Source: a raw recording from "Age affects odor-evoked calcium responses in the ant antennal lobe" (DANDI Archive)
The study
The authors image the antennal lobe of living clonal raider ants (Ooceraea biroi) while giving general odorants, alarm pheromones or paraffin oil solvent, and ask whether odour coding differs between young, nurse-like ants (about two weeks old) and older, forager-like ants (about two months old).

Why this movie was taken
It is one of many recordings across ages, odours and two concentrations (3% and 48%). This is a 16-day-old worker given 48% propionic acid, a general odorant, triggered from 2.4 to 7.4 s. GCaMP6s in Orco-positive olfactory sensory neurons reports calcium in their axons in the glomeruli. Right antennal lobe, two-photon; up is lateral, right is anterior, though the picture may be rotated or mirrored. Top row: mean of 4 planes 25-70 µm deep; bottom row: mean of 4 planes 85-130 µm deep; glomeruli outside these are missed. Left: fluorescence. Right: dF/F against the first 3 volumes (dark grey no change, brighter a rise, black a fall). 40 volumes 1.21 s apart, 0-47.18 s; 0.385 µm per pixel. Planes are aligned in x and y only: depth motion can give flicker or lobe-wide mottling, and bleaching slow dimming. Rows have separate contrast.

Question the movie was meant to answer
Does calcium in the glomeruli change around the odour, and if so where, when and for how long?

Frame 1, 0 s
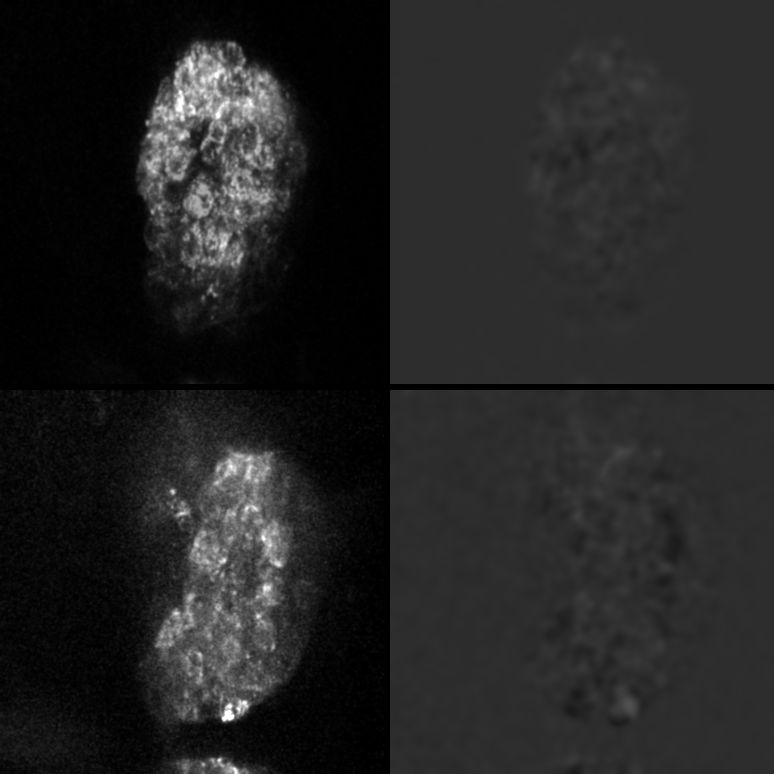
The antennal lobe is the ant's first olfactory relay, here seen before any odour arrives. Olfactory sensory neurons in the antenna send axons into it, and in insects generally, neurons sharing a receptor converge on the same glomerulus, where they contact projection neurons and local interneurons. When an odorant opens receptor-Orco channels, the cells fire and calcium enters their axon terminals, which GCaMP6s reports, so the signal is sensory input rather than the lobe's output.

Those terminals fill the lobe with tightly packed glomeruli. Many show brighter rims around dimmer cores in the shallow slab, probably because sensory axons crowd the outer shell. Resting brightness mixes axon density, sensor expression and baseline calcium, so the brightest deep patch, at the medial edge, need not be the most active.

Propionic acid will test which inputs change, in either direction, because receptors that are active at rest can also be shut by an odour, as in flies [PMC5676773]. Flies detect many acids with ionotropic receptors. Some of those neurons lack Orco but several also express it [PMC9020824], so in ants part of an acid response might be invisible here.

For now the axons are at rest: dF/F is nearly flat in both slabs, with faint mottling and a slight rise near that medial patch. This volume is part of the baseline, so flatness is expected, and the mottling shows the noise a response must exceed.

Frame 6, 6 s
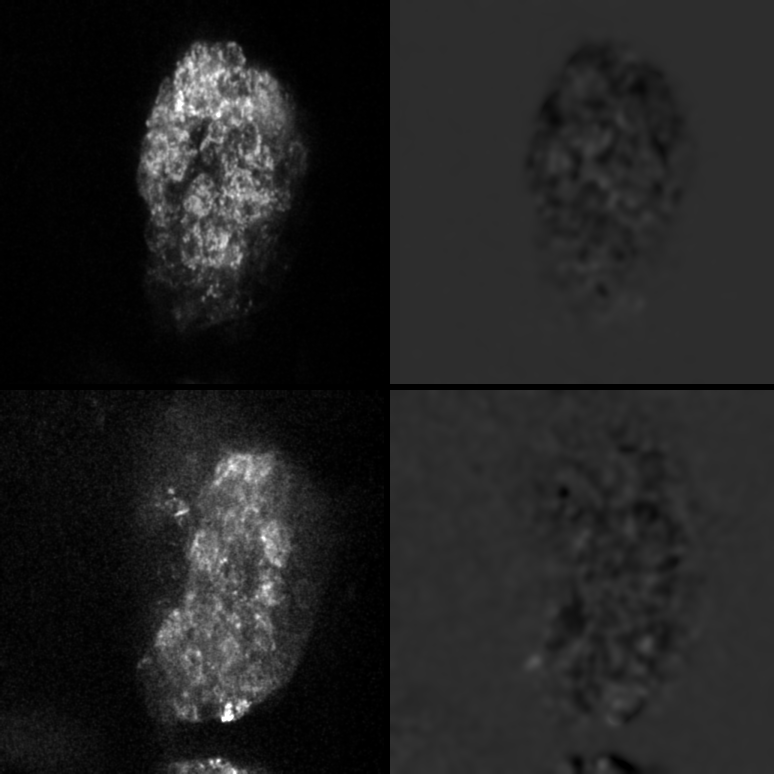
About 3.6 s after the odour trigger, sensory axons across the antennal lobe begin to dim instead of brightening. At 4 and 5 s both slabs average within 2% of rest. At 6 s the average drops to about 5% below rest in the shallow slab and 4% in the deep one, with nearly half the lobe beyond a 5% fall. A group of anterolateral shallow glomeruli already falls about 8%. In this ant's ethanol recording, lateral glomeruli brighten abruptly at the same time after the trigger, so 6 s is when odour effects can be expected.

The shallow glomeruli keep their outlines almost unchanged, so a large shift in depth is unlikely to cause this first drop. Odour could lower axonal calcium by shutting receptors that are active at rest, which would slow spontaneous firing. Acid entering the axons could also dim the sensor without a change in calcium.

Some small movement is present: at 5 s the deep medial patch dims for one volume while the tissue beyond the medial edge brightens, and both swing back at 6 s. A tiny posteromedial spot brightens in that same volume. It is smaller than most glomeruli and could be axons moved into the imaged planes. No whole glomerulus shows a convincing rise.

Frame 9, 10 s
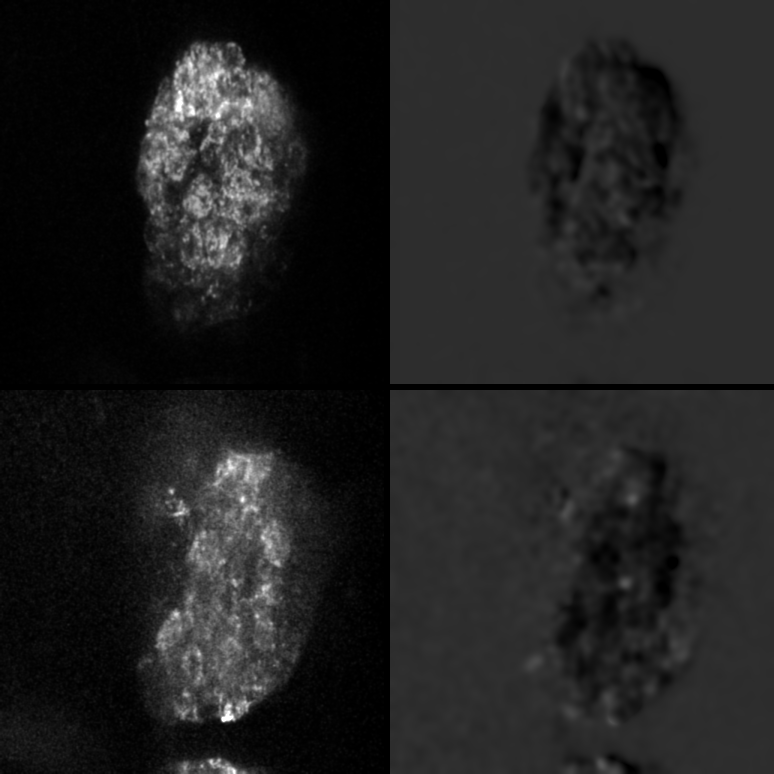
Sensory axons now dim across most of the antennal lobe, and the fall keeps deepening after the odour trigger ends at 7.4 s. The shallow slab holds steady from 6 to 7 s, then both slabs drop to about 9% below rest by 10 s, with roughly 70% of the lobe more than 5% down. The anterolateral shallow glomeruli lead, at about 20% below rest, and they dim as a block while keeping their fine texture. No glomerulus shows a convincing rise.

Bleaching should be steadier and more even. Displacement alone also fits poorly in the shallow slab, because the resting anatomy is almost intact there. A drop in resting calcium is a good candidate: in flies, odours can shut receptors that are active without odour and silence sensory neurons [PMC5676773]. Propionic acid offers another route, because short-chain fatty acids cross membranes and acidify the cytosol [PMC12338859], and green fluorescent sensors generally dim in acid. This recording cannot separate the two.

In the deep slab, small bright points appear beside the falls and the texture changes more, so some axons are probably also shifting through the planes. The posteromedial spot persists without growing.

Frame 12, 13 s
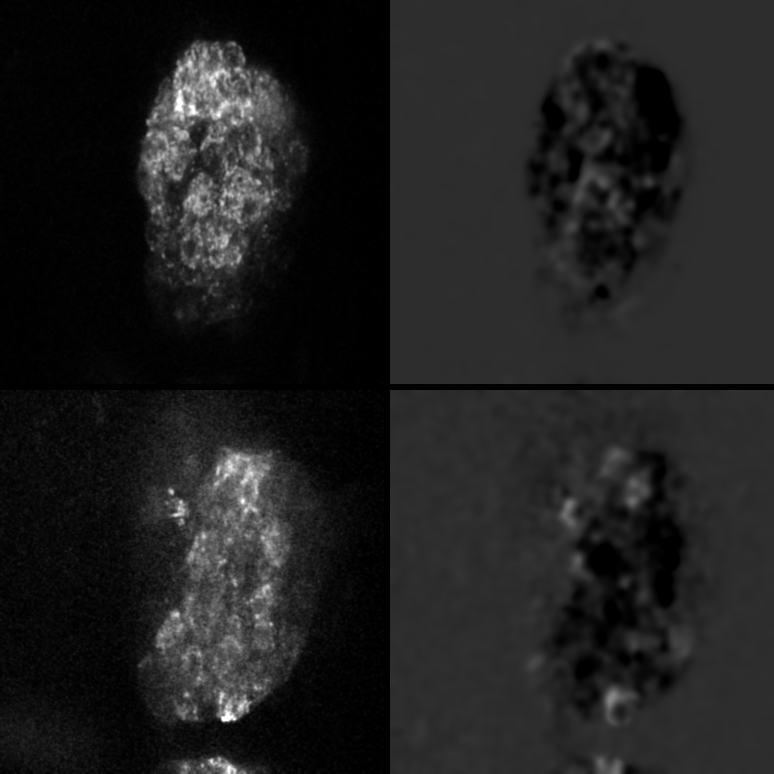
About 6 s after the odour trigger ends, the dimming of the sensory axons is still deepening, and the antennal lobe is now also deforming. The shallow slab reaches about 14% below rest and the deep slab about 12%, while the anterolateral shallow glomeruli reach about 33% below rest. The fall has grown steadily since 6 s, more slowly than a firing change alone would predict, which would suit lingering odour or slow clearance of acid from the tissue.

In this ant's other propionic acid recording, the same regions dim over the same seconds, with a closely matching map, so random movement is a poor explanation for the whole pattern. Movement is nevertheless added to it: shallow glomeruli start to change their outlines from 11 to 13 s. Beside the bright medial patch of the deep slab, a partial ring-shaped rise surrounds a darker core, as expected if an axon-rich shell enters the planes.

Two lateral patches in the deep lobe and a separate posterolateral axon cluster also brighten. Delayed calcium is possible there, but they are small and grow as the anatomy changes, so displacement is likelier. The posteromedial spot fades slightly.

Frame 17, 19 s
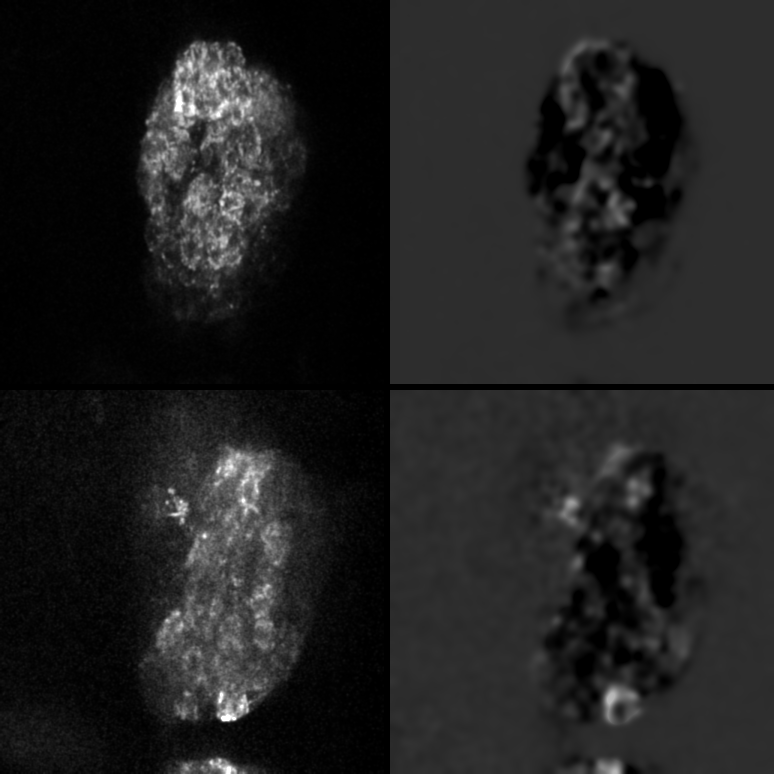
The dimming of the sensory axons reaches its deepest point about 10 s after the odour trigger ends, then begins to reverse. At 17 s the shallow slab averages 19% below rest and the deep slab 14%. By 19 s they have climbed to about 16% and 11%. The anterolateral shallow glomeruli bottom out near 40% below rest, and they, the lateral glomeruli and the medial glomeruli turn first. The anterior and posterior margins keep falling, to about 25-35% below rest, so the recovery differs between groups of inputs. Bleaching cannot produce the upturn.

The lobe also keeps deforming through these seconds, which limits any reading of single glomeruli. A brief jolt at 17 s shows the movement directly: the dark core of the deep medial ring fills in for one volume as the tissue beyond the lobe's medial edge drops, and both reverse by 18 s, too fast for GCaMP6s. During that jolt the anatomy looks slightly more like its resting state, yet the lobe is no brighter. Displacement is therefore not the main cause of the dimming.

The posteromedial spot nearly disappears in the jolt, as a shifting structure would. No glomerulus rises as a whole in step with the odour.

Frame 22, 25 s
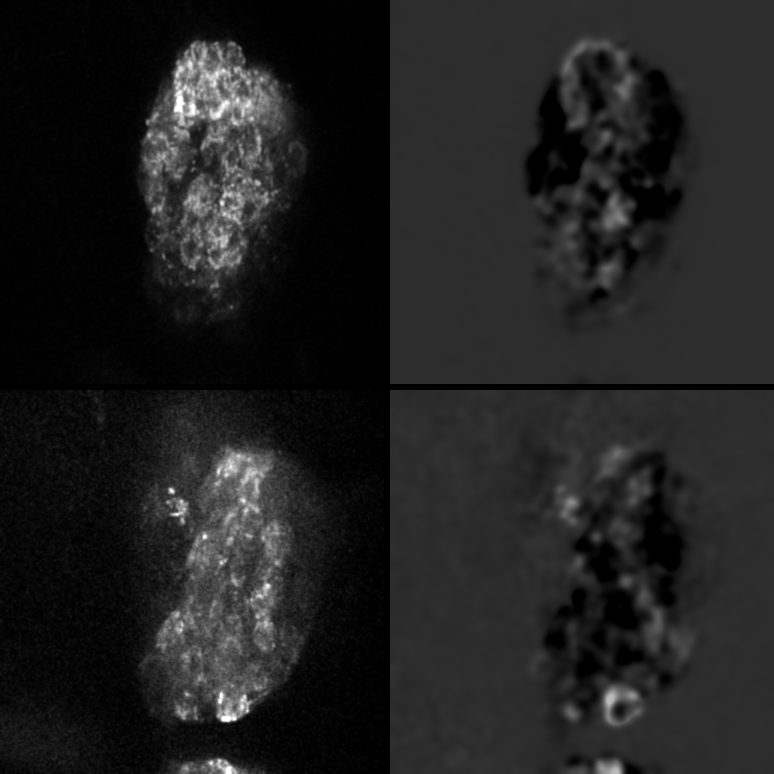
The sensory axons are recovering from the dimming, 12 to 18 s after the odour trigger ended, but not everywhere. The anterolateral shallow glomeruli climb from about 35% to 20% below rest, and the medial shallow glomeruli from about 16% to 9%. The posterior margin stays near 27% below rest and the anterior margin near 35%. The deep slab has lifted only a little, to about 9% below rest. The anterolateral glomeruli regain brightness while the lobe's anatomy stays in its displaced arrangement, so returning tissue does not readily explain them. Returning resting activity would, as would clearance of acid from the axons.

The lobe is almost still between jolts. A second jolt, at 23 s, resembles the one at 17 s: the deep medial ring's dark core fills in for one volume as the tissue beyond the lobe's medial edge drops, then both recover by 24 s. The deep anatomy briefly looks more like its resting state, yet the deep lobe is slightly dimmer, again separating the dimming from the displacement. Intermittent muscle or gut movements are possible causes.

A small spot brightens beside the medial ring by 25 s. It is separate from the earlier posteromedial spot, and too late and small to count as an odour response.

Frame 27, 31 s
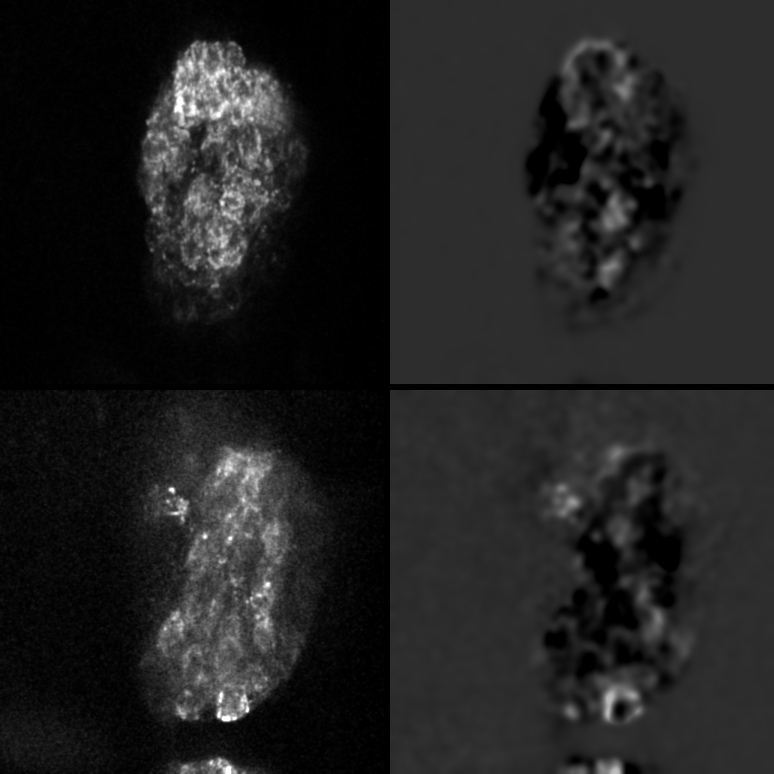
Recovery continues in the shallow antennal lobe, 18 to 24 s after the odour trigger ended, while the deep slab has stalled. The anterolateral glomeruli lift from about 21% to 8% below rest, and the lateral and medial glomeruli come within a few per cent of it. The anterior margin has started to lift, to about 26% below rest, whereas the posterior margin has not moved. Bleaching cannot reverse, so it did not cause these falls. The overall anatomy does not return towards its resting state over these seconds, so the recovery is unlikely to be tissue sliding back.

Inputs that recover at different rates could belong to receptor types suppressed for different times, or to tissue that clears acid at different rates. Displacement remains part of the picture where the anatomy has changed most, along the posterior margin and in the deep slab, so the persistent falls there are harder to interpret.

The deep medial patch now shows a nearly complete axon-rich rim around its dark core, and the posterolateral axon cluster's rise varies before broadening by 31 s. No jolt as strong as those at 17 and 23 s appears.

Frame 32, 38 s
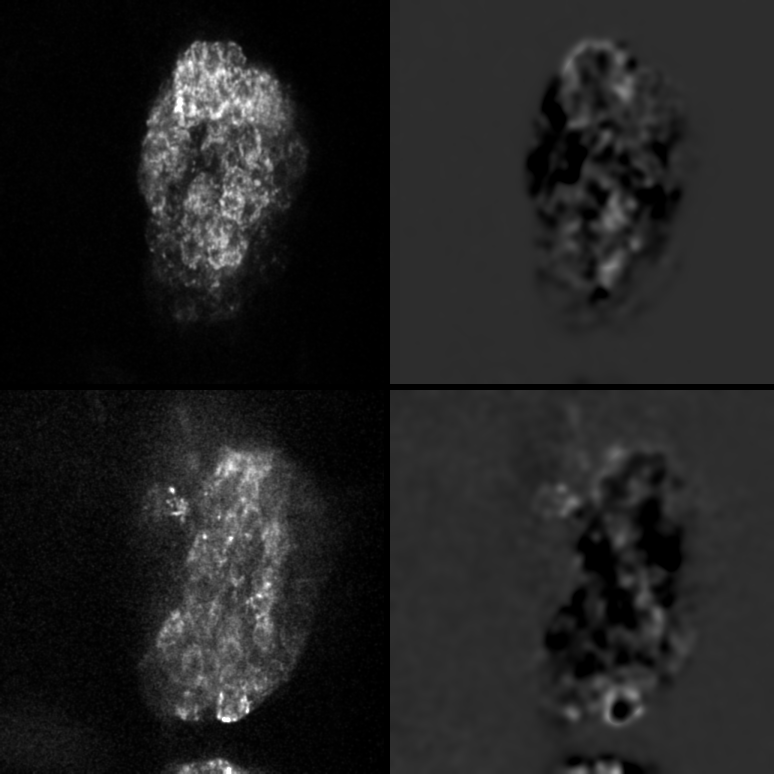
The anterolateral shallow glomeruli finish their recovery, returning to within 1% of rest by 36 to 38 s, about 30 s after the odour trigger ended. Their full cycle of dimming and return took about half a minute. The lateral and medial shallow glomeruli are also at rest level. The anterior and posterior margins are still about 20% and 23% below rest but rising slowly. A transient odour effect that wears off fits this better than tissue resting at a new depth, although the altered outlines show that the lobe has not gone back to its first position. The deep slab goes the other way, slipping to about 11% below rest, perhaps through further displacement and some bleaching.

A third jolt comes at 36 s, clearest in the shallow slab: for one volume the glomeruli look more like their resting selves, and the tissue beyond the deep lobe's medial edge drops. It largely reverses by 38 s. The anterolateral glomeruli keep their recovered brightness throughout, and the posterior margin stays dim.

The posterolateral axon cluster's rise fades by about half while its bright points keep their arrangement, and the medial patch's core darkens further. A small depth shift would explain both.

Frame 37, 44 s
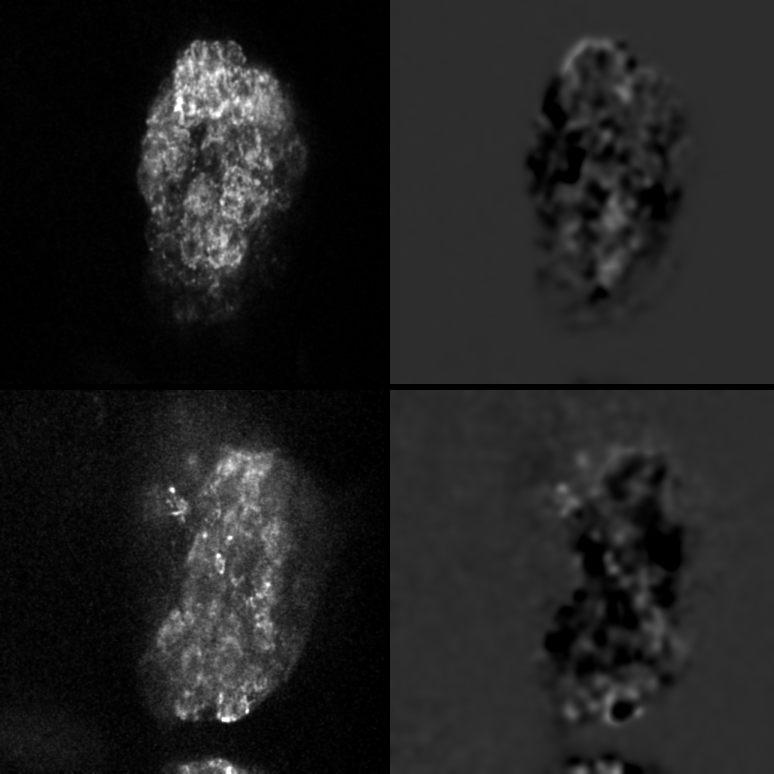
The antennal lobe is jolted again at 41 s, the strongest such event in the shallow slab. For one volume many glomeruli look much more like their resting selves, the tissue beyond the deep lobe's medial edge drops, the medial patch's dark core partly fills, and the posterolateral axon cluster dims. These changes fade over the next two volumes, although the medial rim stays weaker. Even in this near-original position the posterior margin is still more than 20% below rest, so its dimming is not only displacement, while the anterolateral glomeruli stay close to rest. By 44 s the posterior margin has begun to recover, to about 17% below rest. The jolts come at uneven intervals, which argues against a regular rhythm.

A few bright points appear in the middle of the deep lobe at 40 s and persist through the jolt to 44 s. They arrive within a single volume, just before the jolt, and stay. Spontaneous calcium in a few axon terminals is possible, but terminals carried into the planes are likelier. They come about 33 s after the odour trigger ended and are smaller than a glomerulus, so they are unlikely to be a response to propionic acid. No whole glomerulus brightens.

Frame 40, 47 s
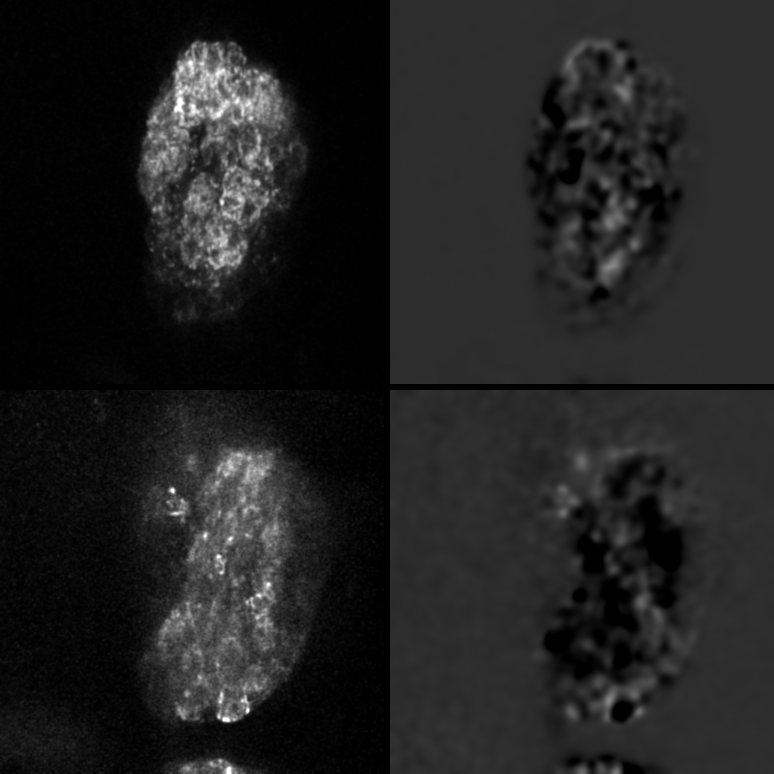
The recording ends with most shallow inputs back near rest, about 40 s after the odour trigger ended. The anterolateral, lateral and medial shallow glomeruli stay within about 3% of rest, and the posterior and anterior margins have eased to about 15% below it. The shallow slab as a whole is only 5% down. The deep slab remains about 13% below rest, where displaced anatomy, bleaching and lasting suppression cannot be separated. The posterolateral axon cluster and the medial patch's dark core with its bright rim persist, and no jolt is evident. The bright points in the middle of the deep lobe remain but do not grow into a glomerulus.

The Orco-positive axons therefore gave no convincing rise to propionic acid, but shallow groups of them dimmed and recovered on a schedule that followed the odour. Suppressed resting input is one explanation and acidified sensor is another. A weak rise could still be hidden beneath the fall or lie outside the imaged planes. Detection through Orco-independent receptors remains possible but untested, and this ant alone cannot settle any age difference.

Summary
In the antennal lobe, the axon terminals of Orco-positive olfactory sensory neurons form glomeruli, and GCaMP6s reports calcium as those neurons send odour information to the brain. At 0 s the terminals were at rest. After propionic acid was triggered (2.4-7.4 s), no whole glomerulus showed a convincing rise. Instead axons across most of the lobe began to dim at 6 s, while the shallow anatomy was almost unchanged. The dimming deepened to about 19% below rest in the shallow slab and 14% in the deep one at 17 s. Anterolateral shallow glomeruli fell furthest, by about 40%, and returned to rest by 36-38 s. The posterior and anterior margins recovered later and only partly. From 11 to 13 s the lobe also began to deform, and brief jolts at 17, 23, 36 and 41 s moved the medial tissue and then largely reversed. By 47 s the shallow slab was 5% below rest, while the deep slab was still about 13% below.

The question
The movie shows an odour-linked change, but a fall rather than a rise. It starts about 3.6 s after the trigger, involves most of the imaged lobe, is strongest in anterolateral shallow glomeruli, peaks about 10 s after the trigger ends and lasts about 30 s there. The same map appears in this ant's repeat recording, and a similar time course in two other ants given propionic acid. This ant's ethanol recording instead shows lateral glomeruli brightening at 6 s, followed by a slow decline without recovery, so a strong rise would have been seen. Whether calcium itself falls is not settled: odours can silence sensory neurons that are active at rest, as in flies [PMC5676773], but propionic acid could also acidify the axons and dim the sensor. Movement adds to the pattern, especially in the deep slab. A weak rise could be hidden, and glomeruli outside the slabs were missed. One ant at 48% cannot test age or concentration.

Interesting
1. The anterolateral glomeruli dim by about 40% and recover fully (6-38 s), while the margins recover more slowly. I am confident that the dimming is real and follows the odour, but only moderately confident that it reports less calcium. Imaging a pH sensor or calcium-insensitive green protein in the same axons, and recording from the antenna, would separate suppressed firing from acidification. A lower dose and solvent trials would show whether it needs high acid.

2. The lobe jolts briefly at 17, 23, 36 and 41 s, at uneven intervals, and each time looks more like its resting anatomy without the remaining dimming disappearing. Muscle, gut or haemolymph pumping could move the brain. I am fairly confident of movement but not of its cause. Filming the body while imaging a calcium-insensitive marker would test this.

3. A small posterolateral axon cluster lies apart from the deep lobe throughout. It may be a separate group of terminals or a passing axon bundle. Its separation in these planes is clear, but its identity is a guess. Tracing it through a full stack with a presynaptic marker would distinguish these.

